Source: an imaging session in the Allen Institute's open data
# Serotonin axons in motor cortex follow the pursuit of water, while nearby neurons report its arrival

About eight minutes into this session, a thirsty mouse began to lose interest. Until then it had licked eagerly at a spout creeping towards it. Afterwards it often let the spout arrive untouched and only then drank. Once it left the spout waiting for 72 seconds.

That lapse pulled apart two signals that had looked like parts of one reward response. Serotonin axons running through the motor cortex brightened by about 30% as the mouse licked towards water it could not yet have. When it drank without that run-up, they showed no measurable change. A tenth of the active cortical neurons around them did the opposite: they largely ignored the run-up and answered the water strongly whether or not the mouse had pursued it.

All measurements below come from one 17-minute recording in one mouse. Findings from other work are cited, and guesses are marked as guesses.

## The circuit and the task

Layer 2/3 of motor cortex combines sensory input with signals about ongoing movement and passes the result to deeper output neurons. It also receives thin, wandering axons from the serotonin neurons of the dorsal raphe nucleus in the brainstem. Raphe cell bodies are known to fire steadily while mice wait for a reward and to burst when they get it, expected or not (Li et al., 2016, Nature Communications). That need not be the message that reaches every cortical area.

This nine-month-old male carried a red calcium indicator, jRGECO1a, in cortical neurons and a green one, jGCaMP8s, in raphe serotonin axons. A two-photon microscope recorded both, 19 times a second, across a 500 µm square of primary motor cortex at a depth of 174 µm. The field held 208 active neurons, probably mostly excitatory. The serotonin signal is pooled from 75 small sites crossed by labelled axons. Several sites may share a parent neuron, and axonal calcium is only a proxy for transmitter release.

The task was a brain–computer interface. After a tone, the brightness of one chosen cell, the conditioned neuron, drove a spout towards the mouth in nine steps. If the spout arrived within ten seconds, the next lick released water. Mice typically learn within minutes to raise the conditioned neuron's activity, while most of its neighbours change little (Daie et al., 2026, bioRxiv preprint). This mouse licked in anticipation from the first trial, so it evidently knew the routine. It sat head-fixed in a tube and could not run. Only licks that touched the spout were recorded.

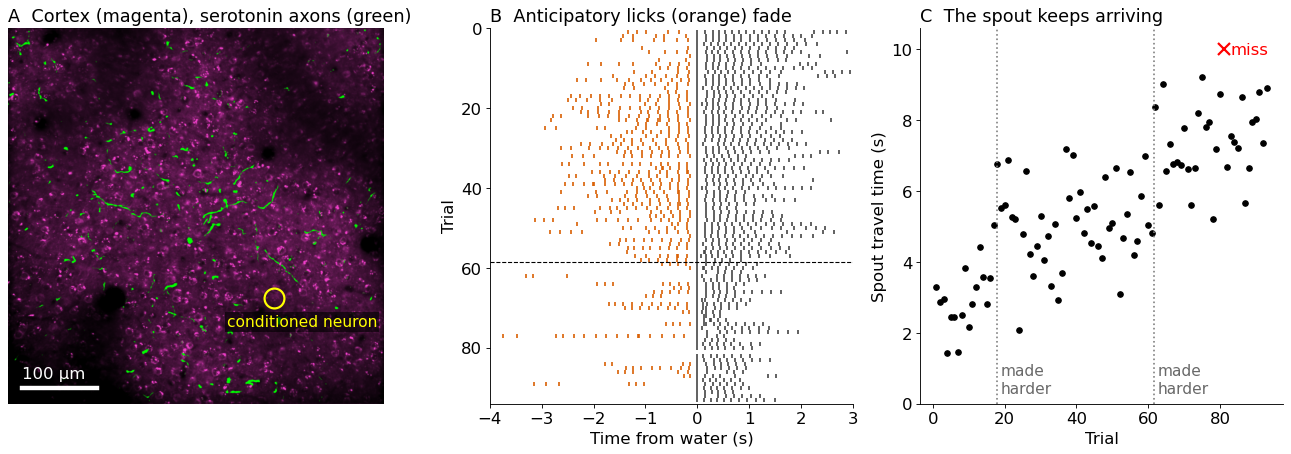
The spout arrived on 92 of 93 trials. The task was made harder twice, near trials 18 and 62, and the median travel time grew from 2.9 to 5.1 to 7.4 seconds. Behaviour changed around trial 58, just before the second increase. In the early trials, up to that point, the mouse made a median of eight licks before the spout was in place. In the late trials it made one. It had never left the spout waiting more than half a second early on, but did so on 14 of 34 late rewarded trials. Fading thirst is the likeliest cause, though longer waits may have added to it.

The late trials supply the key comparison. On 13 of them the mouse licked at least three times in the two seconds before water. On 18, mixed in among them, it did not lick at all in that interval. The water was the same, and so was the drinking: 6.6 against 6.7 licks in the first second.

## Serotonin axons rise with pursuit

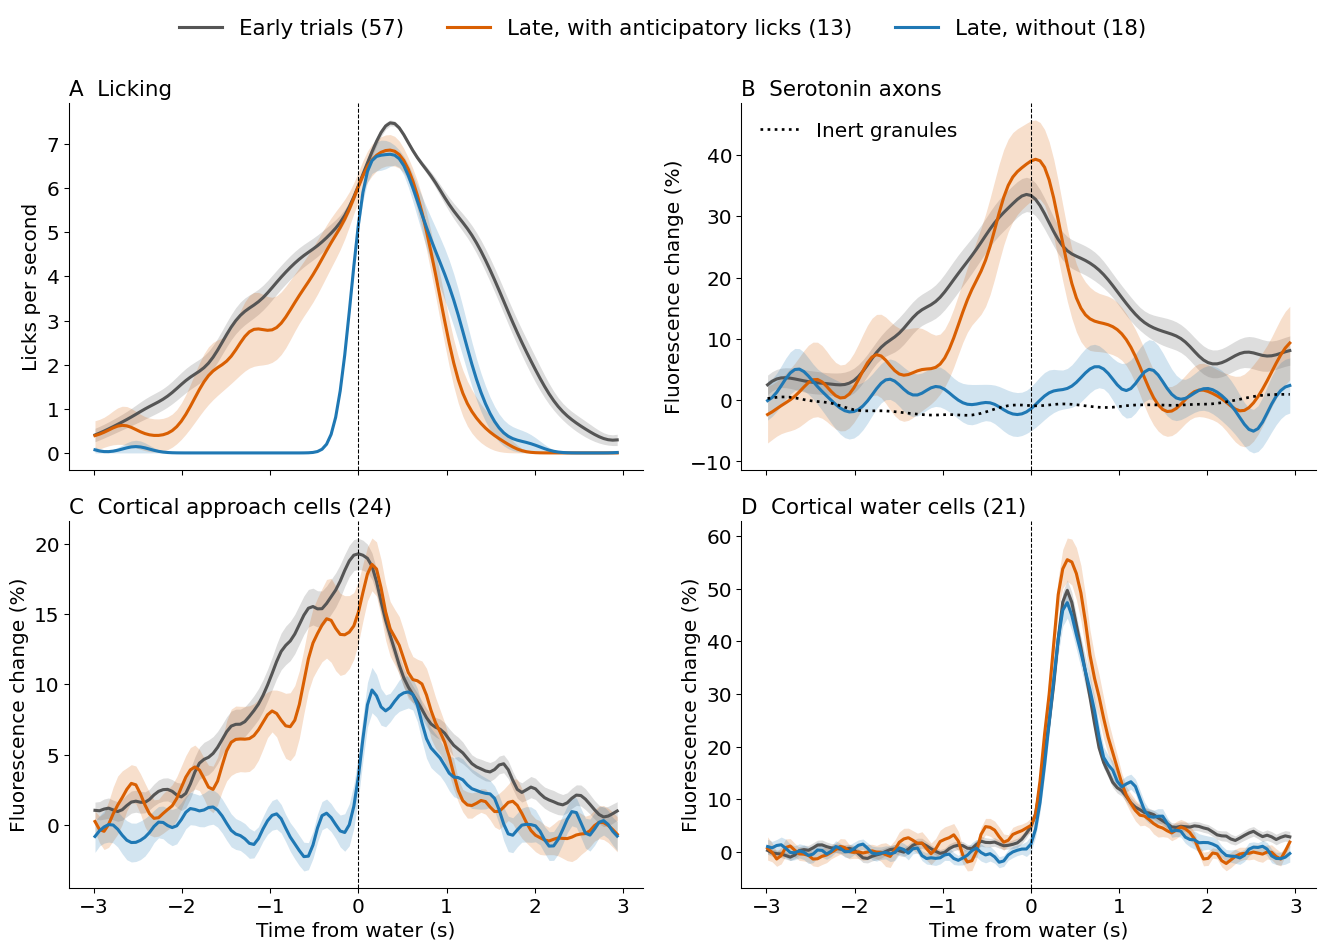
On early trials the axons did not brighten at the tone. They climbed as the mouse began to lick, reached half their peak 0.9 seconds before water, and peaked as it was released. They then declined, although the mouse was now licking fastest. Over the second centred on water they were 30 ± 2% brighter than just after the tone (mean and standard error, as in the figure's shading). The rise appeared on 54 of 57 early trials.

Late in the session the same axons rose by 33 ± 6% when the mouse licked in anticipation, and by 0 ± 3% when it did not (p = 0.0005). Because these trials were interleaved, fading of the indicator cannot explain the difference. Across the session, the size of the rise followed the number of anticipatory licks, with a rank correlation of 0.71.

Lick rate alone did not drive the axons. The first second of dry, anticipatory licking raised them by 16 ± 2% on early trials. The first second of drinking without a run-up, at a faster lick rate, raised them by only 3 ± 3%. Their resting brightness fell by about 14% over the first few minutes, perhaps as the indicator faded. It then held roughly steady as the mouse lost interest, even through the 72-second pause. What the axons lost along with the mouse's eagerness was their ramp.

Thin axons are vulnerable to brain movement, and the brain did shift sideways by about 1 µm during eager licking. Inert fluorescent granules in the same tissue offer a control. Individual granules brightened or dimmed in similar numbers, and together they changed by only −1%. Among the 25 clearest axon sites, 13 brightened significantly and at most one dimmed. On 12 eager trials when the image hardly moved, the axons still rose by 28 ± 8%. Discarding everything that varied with image movement, which also discards real activity tied to licking, left rises of 11% on early trials and 21% on late trials with anticipation. The ramp is therefore very probably real, though its exact size is uncertain.

The axons may not all be alike. One clear site peaked before water and another about a second after it. One of the brightest hinted at a response to water alone. A few faint sites dimmed, but no more often than the granules did. The pooled signal could hide a minority of fibres with a different message.

The ramp resembles the waiting activity known from raphe cell bodies, but their burst at reward has no clear counterpart here. One guess is that the serotonin neurons serving motor cortex are driven mainly by active expectation or effort. Another is that water had simply lost its value on the trials without anticipation, so that both the licks and the serotonin response disappeared. Arousal, or the movement of straining towards a distant spout, would fit too. This session cannot choose among them.

## Cortical water cells answer with or without pursuit

Twenty-one neurons, 10% of the population, responded with a brief burst when water was released. Their combined signal peaked 0.41 seconds later and stayed above half its height for only about 0.4 seconds, much less than the drinking bout. Individual cells peaked between 0.2 and 0.7 seconds. The most reliable brightened by more than 20% on every one of the 91 rewards examined.

These cells were not reporting licking as such. The onset of dry licking changed them by only about 1%. Nor did they report the spout's arrival. On the 14 trials when the mouse left the spout waiting, they stayed flat as it came into place and rose by about a third once the mouse took the water.

Their combined response survived the loss of eagerness. It averaged 35% on early trials, 43% on late trials with anticipation and 35% on late trials without. Late in the session, then, pursued water drew a response about a quarter larger (p = 0.01), but unpursued water still drew as much as water had at the eager start. The cells were identified from early trials alone, so the late values are an independent test. Beneath this average, a few cells grew stronger and a few weaker. The group even answered the drop taken after the 72-second pause.

In a simple tone–water task, motor cortex pyramidal neurons responded to novel rewards and then habituated over a week of training (Lee et al., 2022, eLife). The cells here showed no overall habituation, though one session is a much shorter test. A brief response that survives a loss of motivation probably reflects the physical event more than its worth. It could be driven by water touching the tongue, the click of the valve, or the switch from reaching to lapping. Whatever its source, it did not need a serotonin ramp beforehand.

## A few neurons join the approach, and many fall quiet

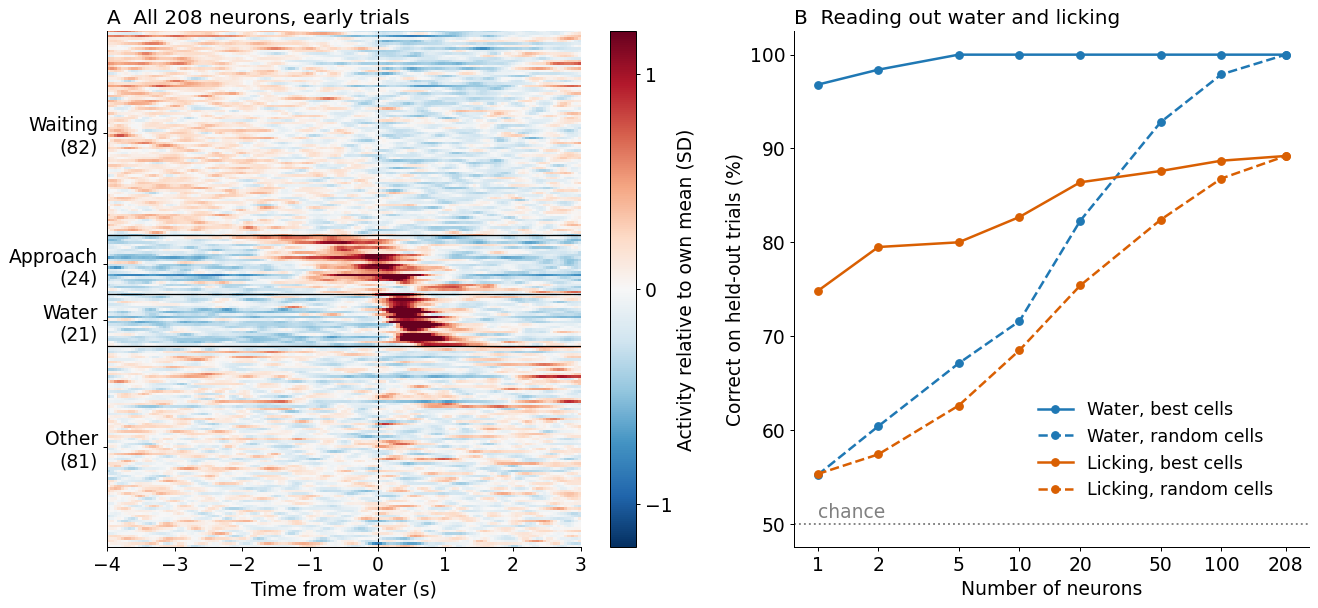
A second group of 24 neurons (12%), the approach cells, behaved much like the serotonin axons. They switched on with the first dry licks, were 15% brighter in the last second before water, and faded during drinking. On late trials they rose by 11% before water if the mouse licked, and not at all if it did not. The approaching spout was thus not enough to drive them.

Unlike the axons, approach cells also responded when a bout began with drinking, by 8% in its first second. They may take part in starting and aiming licks. Their activity is the hardest to separate from brain movement, and discounting movement left about a third of the amplitude. Yet they still rose by 10% on the eager trials when the image hardly moved.

The resemblance to the axons does not show that serotonin drives these cells. The two signals were correlated across trials at 0.60, but no significant link remained after allowing for lick count and time in the session. A shared drive related to pursuit is the simpler explanation.

The largest group ran the other way. Eighty-two neurons (39%), the waiting cells, were more active while the mouse waited than while it drank. The difference was modest, about 6.5% of their brightness. They began to fall a few tenths of a second before the tongue first touched the spout, and they fell during drinking whether or not serotonin had risen. Seventy-two cells still qualified under a stricter correction for light from surrounding tissue. About a quarter of the inert granules also dimmed during drinking, so movement may inflate the count. The quietening itself is real: on late trials, the waiting cells spent less than half as much time bursting during drinking as during the wait. For all three groups, nearly every cell picked out on half of the trials kept the direction of its response on the other half.

Licking therefore quietened up to twice as many neurons as the approach and the water together excited. A plausible mechanism, untested here, is that the input which starts a lick bout also recruits local inhibitory neurons.

## One neuron can announce the water

The water signal was concentrated in very few cells. The best single neuron distinguished a half-second of drinking from the half-second of dry licking just before water with 97% accuracy on held-out trials. The best five made no errors. Neurons picked at random did much worse: 20 gave 82%, and 50 gave 93%.

Whether the mouse was licking at all was more thinly spread. The best neuron gave 75%, the best 20 gave 86%, and all 208 gave 89%. A readout learned on early trials still scored 88% on late ones, so the cortical pattern for licking largely survived the change in motivation. Chance was 50%, but a sterner benchmark is the inert granules, whose movement alone gave 70% for water and 74% for licking.

Water cells also varied together, though weakly. Their responses from one reward to the next had a mean pairwise correlation of about 0.06, against 0.006 for all pairs of neurons. Between lick bouts, when they were mostly silent, they were hardly more correlated than other cells, at 0.01 to 0.02. A shared input at the moment of water could produce this, as could connections among the cells themselves.

## The conditioned neuron did not learn, and did not need to

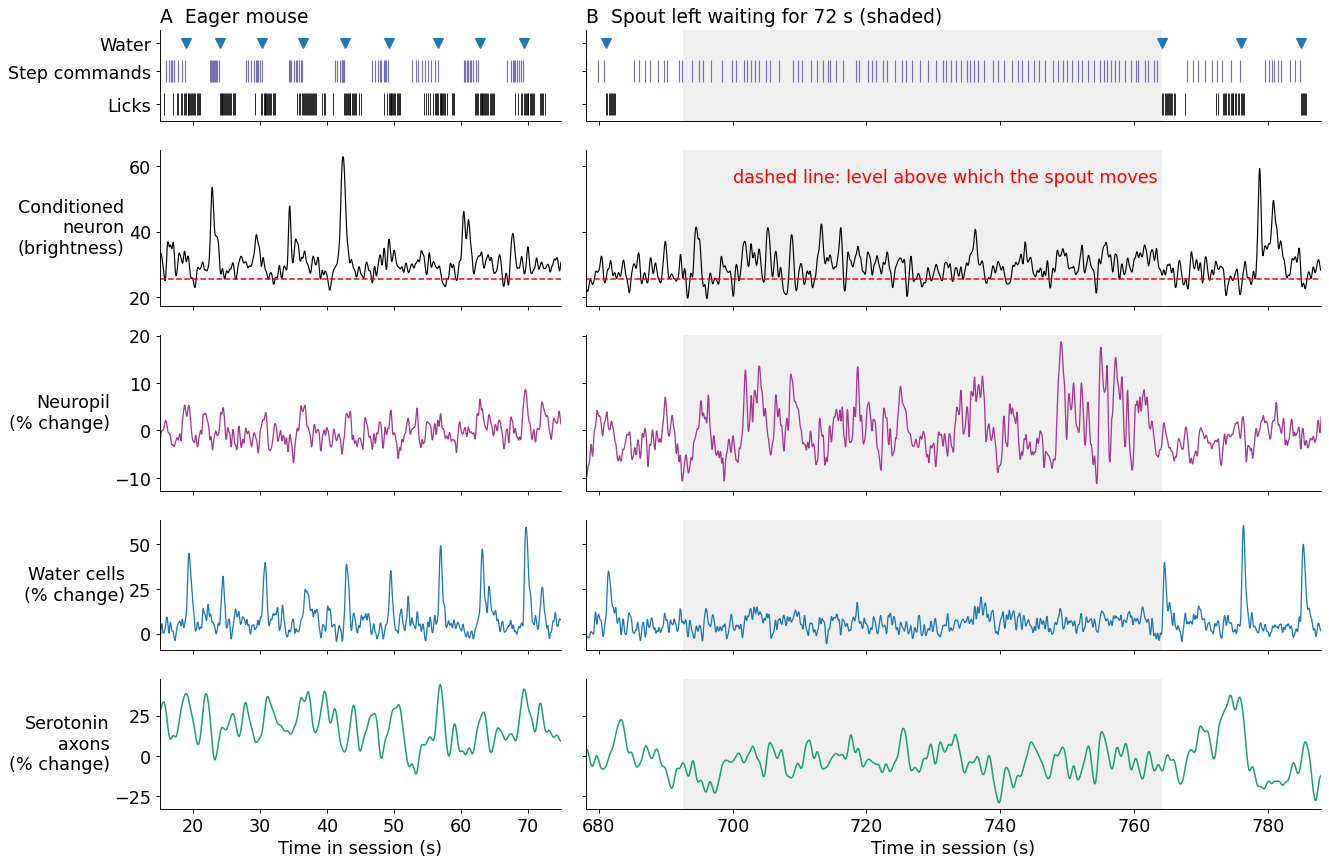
A success rate of 99% looks like mastery of the interface, but the conditioned neuron tells another story. The brightness needed to move the spout lay below the cell's usual level, and the cell exceeded it 65% of the time (more in the smoothed trace shown). Background fluorescence, noise and any small unresolved events therefore pushed the spout along almost continuously.

The neuron produced just 26 large bursts in the whole session. Only 21 trials contained one while the spout was travelling, and those trials were about a second quicker. Bursts supplied 17% of the total drive. With them removed, the remaining signal would still have delivered the spout in time in an estimated 97% or more of attempts. During the 72-second pause, when there was nothing to gain, the cell generated 1.2 step commands per second, against 1.1 during late trials.

The neuron was not indifferent to the task. It belonged to the waiting cells, and it was one of a handful of neurons with a quick response to the start of a trial. Half of its bursts began within a second either side of the tone, nearly three times the chance share. But its activity during spout travel did not grow over the first 60 trials (rank correlation −0.02). Its bursts thinned from 2.6 per minute on early trials to 0.6 on late ones.

This differs from the usual result in this task, and the likely reason is that water came almost regardless of what the cell did. Making the task harder slowed the spout without making bursts necessary. While the mouse was eager, the size of the serotonin ramp did not predict the neuron's activity on the next trial either. With no learning to explain, that says little about whether serotonin can teach.

## Cortical fluctuations grow early, and large waves come with idleness

The neuropil, the mesh of cortical axons and dendrites between the cell bodies, gives a summary of local activity. Between lick bouts its fluctuations grew through the session. Their standard deviation was 2.3% in the first 17 trials, 3.3% in trials 18 to 38, 3.7% in trials 39 to 58, 4.5% in the late trials and 5.5% during the long pause. Near the end of that pause, waves of up to 19% came about once a second. They ceased roughly two seconds before the mouse drank.

Movement does not explain the growth, since the image became steadier and the granules flickered less. The surges were widely shared. Under the stricter correction for surrounding light, 84% of waiting cells and about 70% of the cells in no group were above their usual level during surges, against 38% of approach and water cells. Coupling between individual neurons remained weak, although the mean pairwise correlation doubled from 0.009 in early lick-free periods to 0.019 in the pause.

Slow, shared fluctuations are a known mark of disengagement across the cortex (Jacobs et al., 2020, Current Biology). Here the change came in two parts. A modest rise came early, as the slower spout lengthened the waits and while the mouse was licking most eagerly, so it need not have been a warning of the lapse. The large waves came only once the mouse had lost interest: 34 of the 36 surges above 10% fell after trial 58. They mostly reflect longer stretches of idleness. At equal times since the last lick, fluctuations were similar in the 20 trials before the behavioural change and after it, at about 3.9%.

Whether serotonin has a hand in this is unclear. The axons' resting level fell over the same early minutes in which the fluctuations first grew, as the figure above shows, but stayed flat as the large waves appeared. Their moment-to-moment relation to the waiting cells was negative early, near zero late and slightly positive in the pause. A gradual fall in arousal, perhaps carried by other modulators, is a reasonable guess, but no pupil measurement was available to test it.

## What this patch of cortex is told

In this mouse, three signals shared the same half-millimetre of motor cortex and changed on different schedules. The background state drifted over minutes towards slow, shared activity. Serotonin input came and went trial by trial, together with the animal's pursuit of water. A small set of neurons marked each delivery of water throughout.

If the pattern holds in other animals, serotonin would reach these neurons most strongly just before outcomes that the animal is actively pursuing. That could let the cortex treat a sought reward differently from one that merely turns up. The somewhat larger response to pursued water on late trials fits the idea, although early trials had a similar ramp and no such boost. This is a hypothesis. Surprise drops of water given to a still-thirsty mouse would test its first step, by showing whether these axons respond to a valued reward that has not been pursued.

